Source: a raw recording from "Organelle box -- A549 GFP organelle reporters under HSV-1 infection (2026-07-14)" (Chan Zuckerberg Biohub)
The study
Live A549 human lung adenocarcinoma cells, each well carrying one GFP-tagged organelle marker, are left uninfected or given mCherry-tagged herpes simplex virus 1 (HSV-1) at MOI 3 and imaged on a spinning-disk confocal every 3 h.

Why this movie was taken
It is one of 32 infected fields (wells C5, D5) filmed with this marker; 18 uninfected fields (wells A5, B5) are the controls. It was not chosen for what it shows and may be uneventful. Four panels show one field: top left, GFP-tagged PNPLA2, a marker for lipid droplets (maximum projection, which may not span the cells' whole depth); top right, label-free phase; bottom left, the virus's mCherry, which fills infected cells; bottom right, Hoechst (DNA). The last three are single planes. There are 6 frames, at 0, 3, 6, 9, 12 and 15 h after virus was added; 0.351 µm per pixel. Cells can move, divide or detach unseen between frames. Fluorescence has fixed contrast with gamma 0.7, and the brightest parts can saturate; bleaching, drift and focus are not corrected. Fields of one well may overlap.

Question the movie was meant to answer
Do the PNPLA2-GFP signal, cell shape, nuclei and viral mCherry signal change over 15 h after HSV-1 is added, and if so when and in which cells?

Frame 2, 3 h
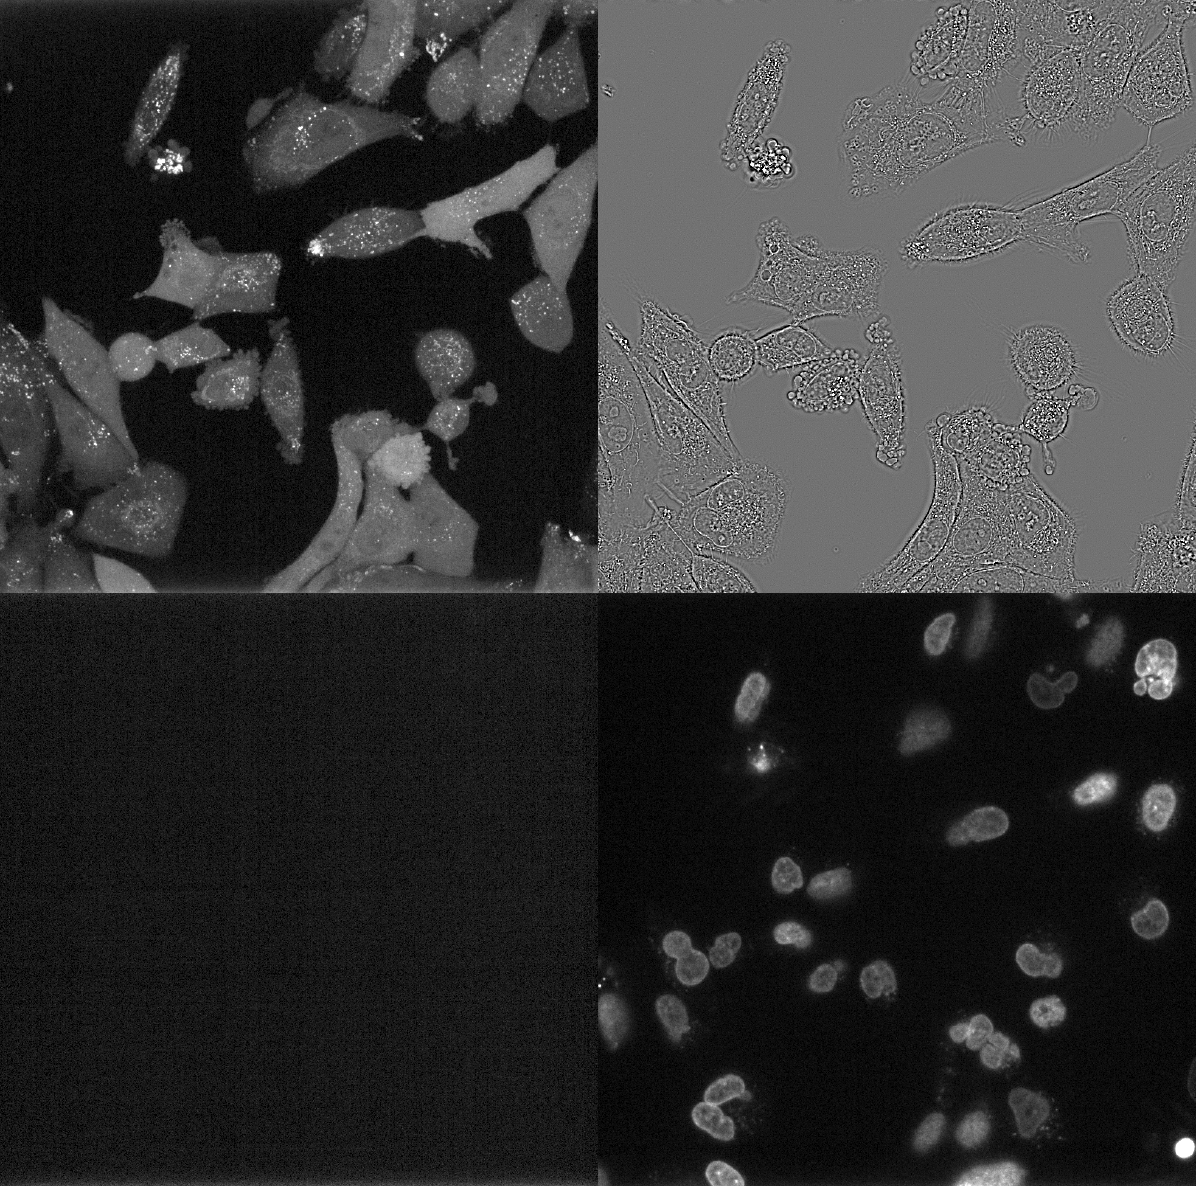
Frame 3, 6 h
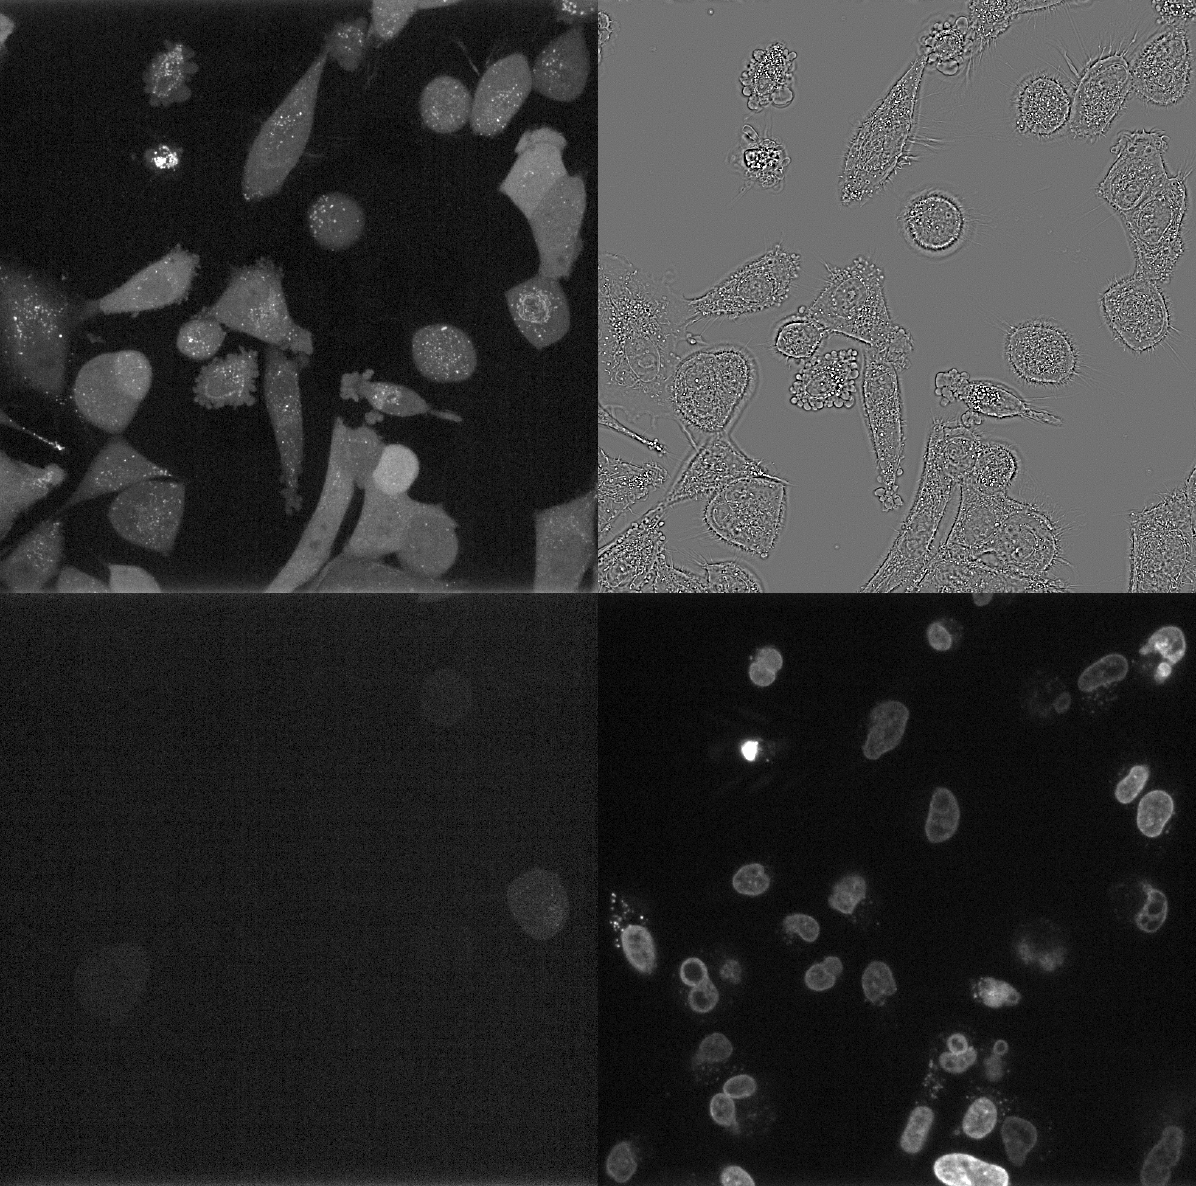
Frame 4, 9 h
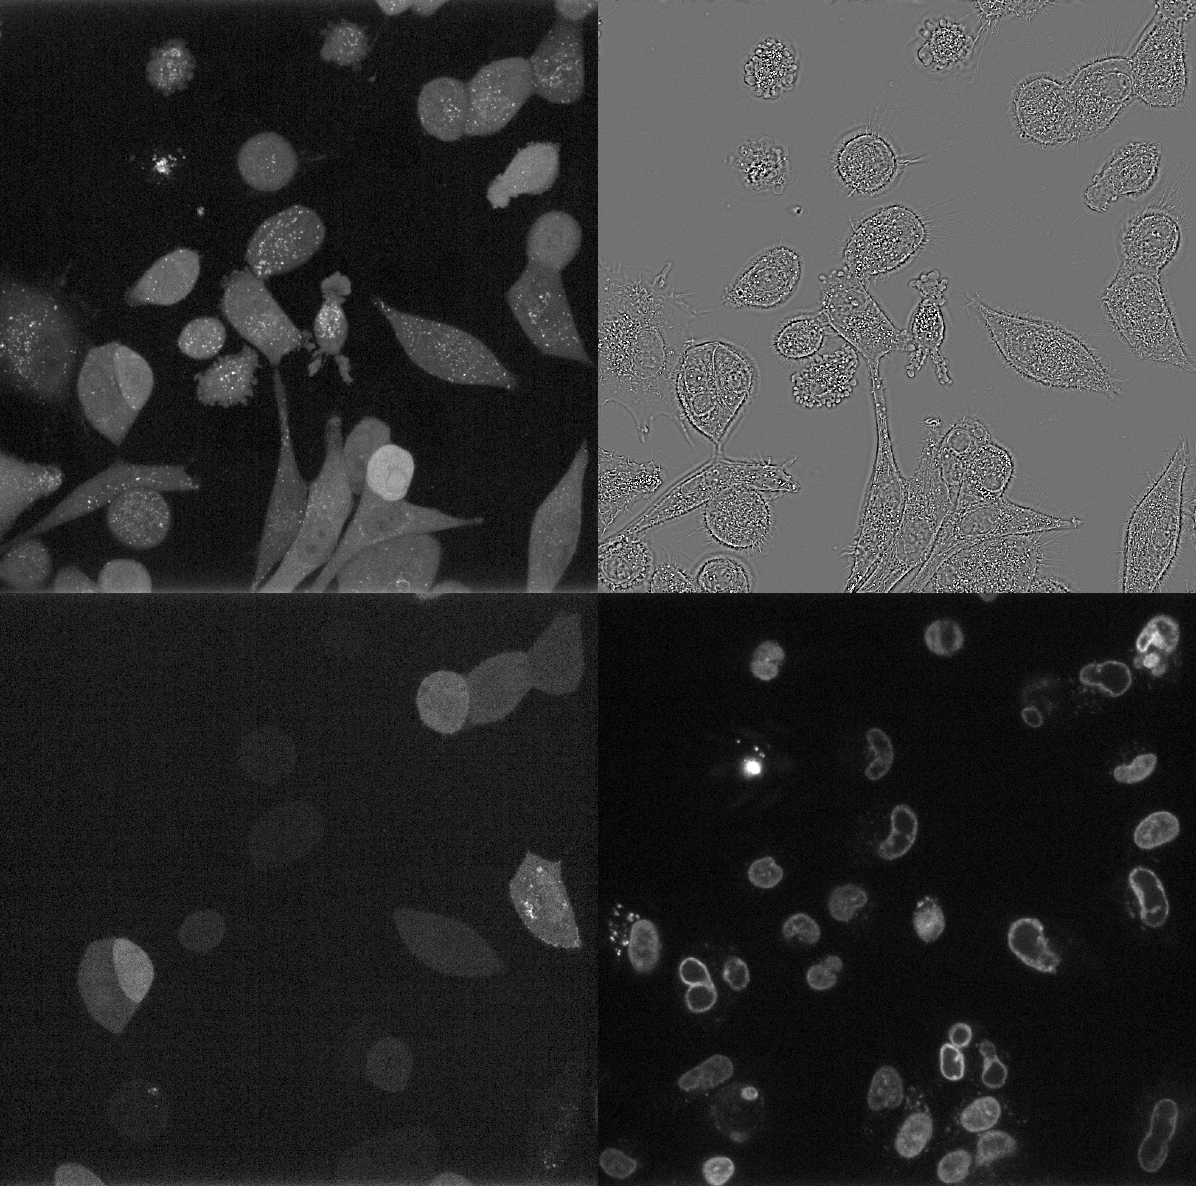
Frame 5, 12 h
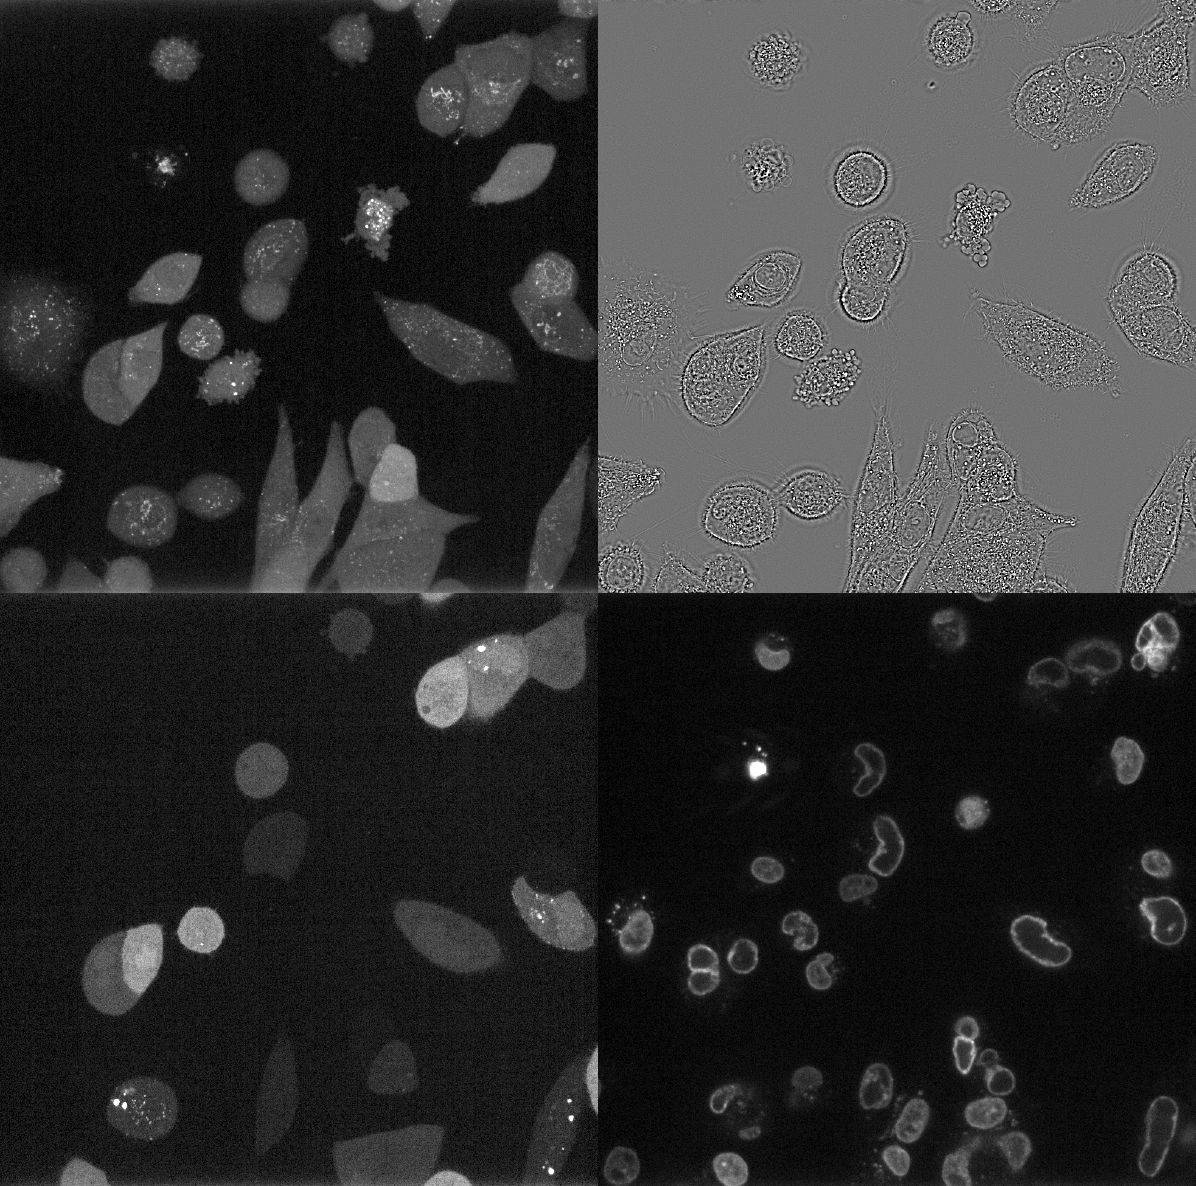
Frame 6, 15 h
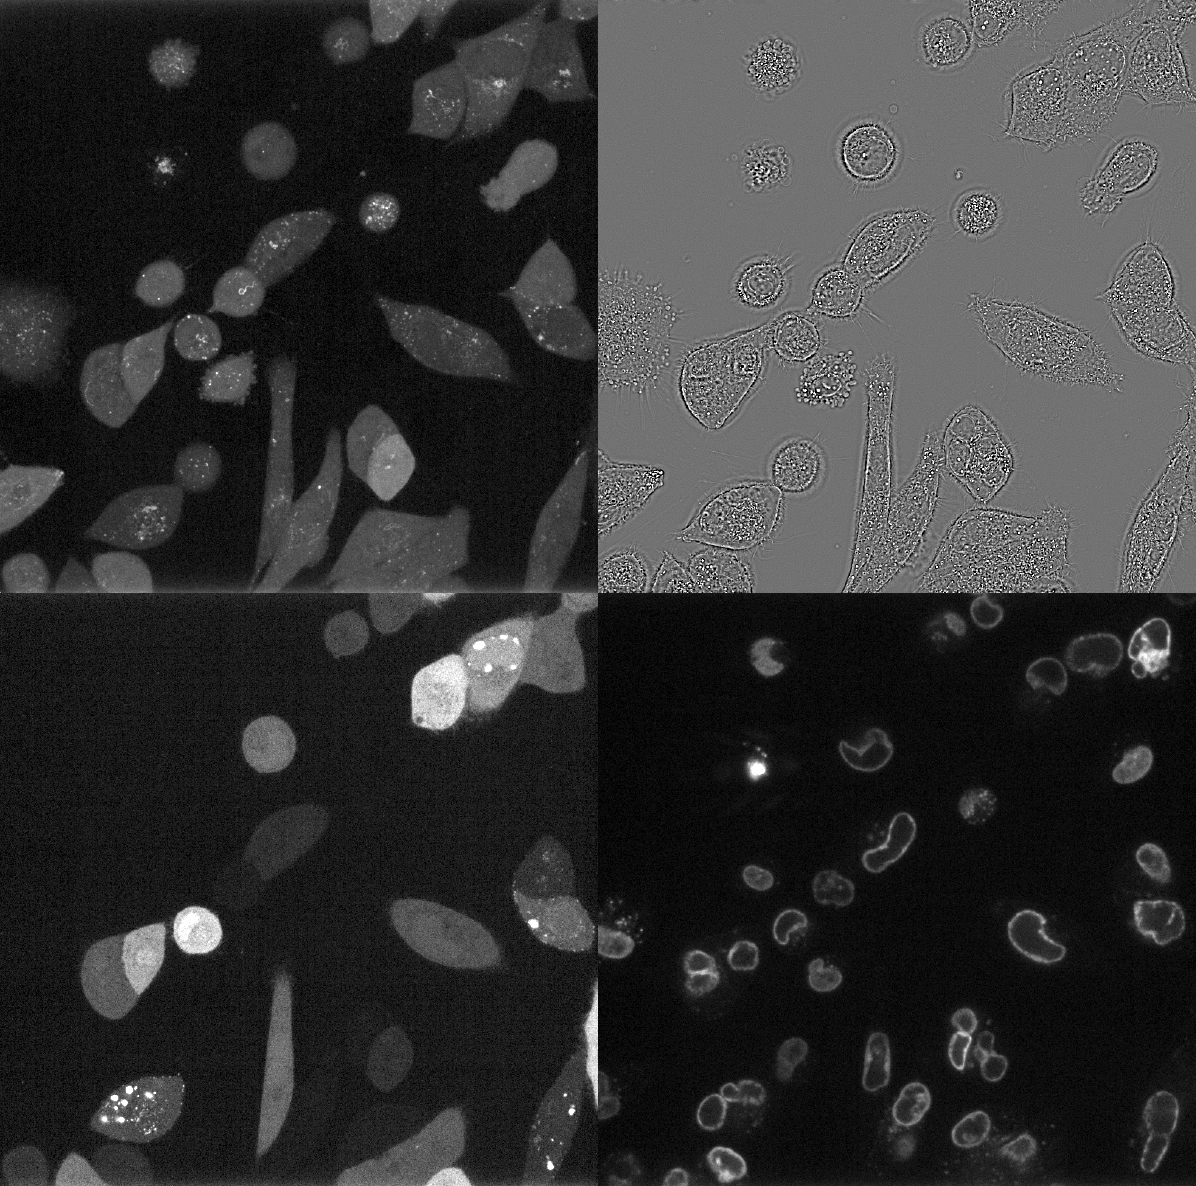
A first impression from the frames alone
Nuclear emptying is uncoupled from reporter level. Seen: the ovoid cell's nucleus is a Hoechst rim from 9 h while its mCherry stays faint to 15 h. The small round cell becomes one of the brightest, yet its nucleus was mostly even at 9 h and only partly hollowed at 12 h. At least two cells look hollow at 6 h before mCherry is detectable. Known: growing replication compartments displace host chromatin. Inference: viral genome replication and reporter output may vary independently, for example through the number of active genomes, promoter class or host shutoff, or emptying may need less expression than assumed.

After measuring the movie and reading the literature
Emptied nuclei mark infection, but poorly gauge brightness
In herpes-infected lung cells, every clearly emptied nucleus scored at 9 h (24 of 24) lay in a cell making the virus's red reporter, but among reporter-positive cells whose nuclei had begun to empty, fuller emptying did not mean a brighter reporter.

What cannot be tested comes first: viral genome replication was not labelled, there are no z-stacks or inhibitor, and the reporter's promoter is not in the record. Any mechanism is inference. The test of complete uncoupling was run and failed.

HSV-1 replication compartments push host chromatin to the nuclear edge, so an emptied nucleus looks like a Hoechst ring. The first reader's cells are as described: the ovoid and bright-PNPLA2 cells are ringed from 9 h yet reach only mCherry 55 by 15 h, and a two-lobed neighbour only 27; the small round cell reaches 771. But the round cell was moderate (43) while its nucleus was still even, and became very bright as it hollowed, which is ordinary coupling. Its lead over the ovoid cell is 15-fold in concentration and about 6-fold after allowing for area. At 6 h a few nuclei show small cavities before mCherry rises above background.

I scored randomised Hoechst crops with mCherry hidden, from four infected fields in two wells plus mock. At 9 h, 24 of 24 emptied nuclei were mCherry-positive, 51 of 59 full nuclei were negative, and 0 of 10 mock nuclei were emptied. Among 48 positive nuclei, score and level were weakly related (rho 0.13, CI -0.19 to 0.41); at 15 h, among 69, rho 0.18 (-0.08 to 0.42). Emptied and partly emptied nuclei did not differ at either time. Full nuclei, however, were dimmer (p=0.04, n=8; p=0.004, n=4), so level does carry information about onset.

The narrowed claim is that, in these four fields, emptying and reporter share onset, but once cavities have begun their extent is a poor gauge of brightness, which spans about 13-fold (P90/P10). Of six emptied nuclei still at 30 or less at 9 h, four rose to 114-282. Only 3 of 20 tracked emptied nuclei stayed at 55 or less, all in this movie.

Could image handling produce this? Hoechst and mCherry are single planes, not projections; the projected GFP was used only for context and background. Gamma was inverted, and saturation can only compress the brightest cells. Planes through lobed nuclei, focus and coarse scoring can weaken a real correlation, but not make rings absent from mock.

The nearest paper opened, PMC5161387, already reports graded, rank-keeping mCherry that follows the number of initiating genomes; PMC6832731 reports concurrent compartment growth and chromatin marginalisation. Only the per-cell comparison of emptying with reporter level was not found in print: a modest extension.

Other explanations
1. Independence of genome replication and reporter output (first reader). For: 3 of 20 tracked emptied nuclei stay at 55 or less while others reach 840. Against: onset is shared, most dim emptied cells catch up (4 of 6), the three persistent ones are in one field, replication unmeasured. About 10%.

2. Ordinary coupling blurred by coarse scoring and a 3 h interval. For: full nuclei are dimmer, all rho point the coupled way, CI to 0.4. Against: emptied vs partial show no difference, tenfold spread. About 15%.

3. Geometry: single planes through lobed nuclei, focus, thickness. For: index misses 17 of 52 eye-emptied nuclei at 15 h; outline sharpness correlates with mCherry at 9 h (rho 0.34, p=0.008) and 12 h (0.25, p=0.03). Against: mock lacks rings; rings persist 6-9 h; nuclear area does not predict mCherry. About 5% as sole cause; certainly adds scatter.

4. Fluorophore maturation lag: probably explains small 6 h cavities before reporter; untested.

5. GFP bleed-through or suppression: not supported (mock rho -0.07; emptied nuclei rho -0.04).

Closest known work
Nearest: PMC5161387 (opened, passages). HSV-1 with CMV-driven mCherry: level varies between cells, tends to keep its rank to 16 h, correlates with a late-gene reporter and with the number of genomes initiating replication. Same: graded, persistent reporter level. Left as new: the per-cell comparison with host-chromatin emptying, in A549 at MOI 3.
PMC6832731 (opened, passages): live Hoechst plus EYFP-ICP4; compartment growth and chromatin marginalisation are concurrent. Same: emptying. Differs: no comparison with reporter brightness across cells in the passages read.
PMC12153267 (opened, passages): genome copies rise 57.8-fold then 5.2-fold across late-protein bins, with f3 and f4 alike; mRNA profiles are similar. Speaks against broad independence of replication and expression.
PMC10901367 (opened, passages): time of first reporter poorly predicts time of replication-linked reporter (R2 0.22-0.23).
PMC6570482 (opened, passages): extreme cell variation; ICP4 rises with compartment stage.
PMC10374626 (opened, passages): compartment-bearing cells as last stage; includes A549.
PMC7948757 (opened, passages): staging by reporter localisation.
PMC5378911, PMC5473834, PMC8673650: abstracts only; chromatin marginalisation.

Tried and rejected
- Enclosed-cavity fraction: gave 0 for obviously hollow nuclei, so discarded.
- Core/rim index as main measure: clean in mock, fails on lobed nuclei; randomised eye scores used instead. One scorer, who had seen some cells before; contrast was set per crop.
- My first claim that emptying says nothing about level: withdrawn, since full mCherry+ nuclei are dimmer.
- The 15 h sheet held only mCherry+ nuclei, so it cannot test whether emptying requires reporter. By index, 1 nucleus at 9 h and 2 at 15 h were hollow without mCherry; not confirmed by eye.
- Unusable crops: 10 mCherry+ at 9 h, 7 at 15 h. Setting all to full or all to emptied: 9 h rho 0.01 or 0.15; 15 h 0.24 (p=0.03) or 0.15.
- 27 index-solid bright nuclei: the 16 shown were mostly lobed or hollow.
- Index hit (333,489) at 6 h was cytoplasmic debris.
- GFP and nuclear area: no correlation.
- Post hoc: in nuclei emptied at 9 h, brighter Hoechst rims go with lower mCherry (rho -0.66; one of six features; includes the duplicate); stage, ploidy or dye could cause it.

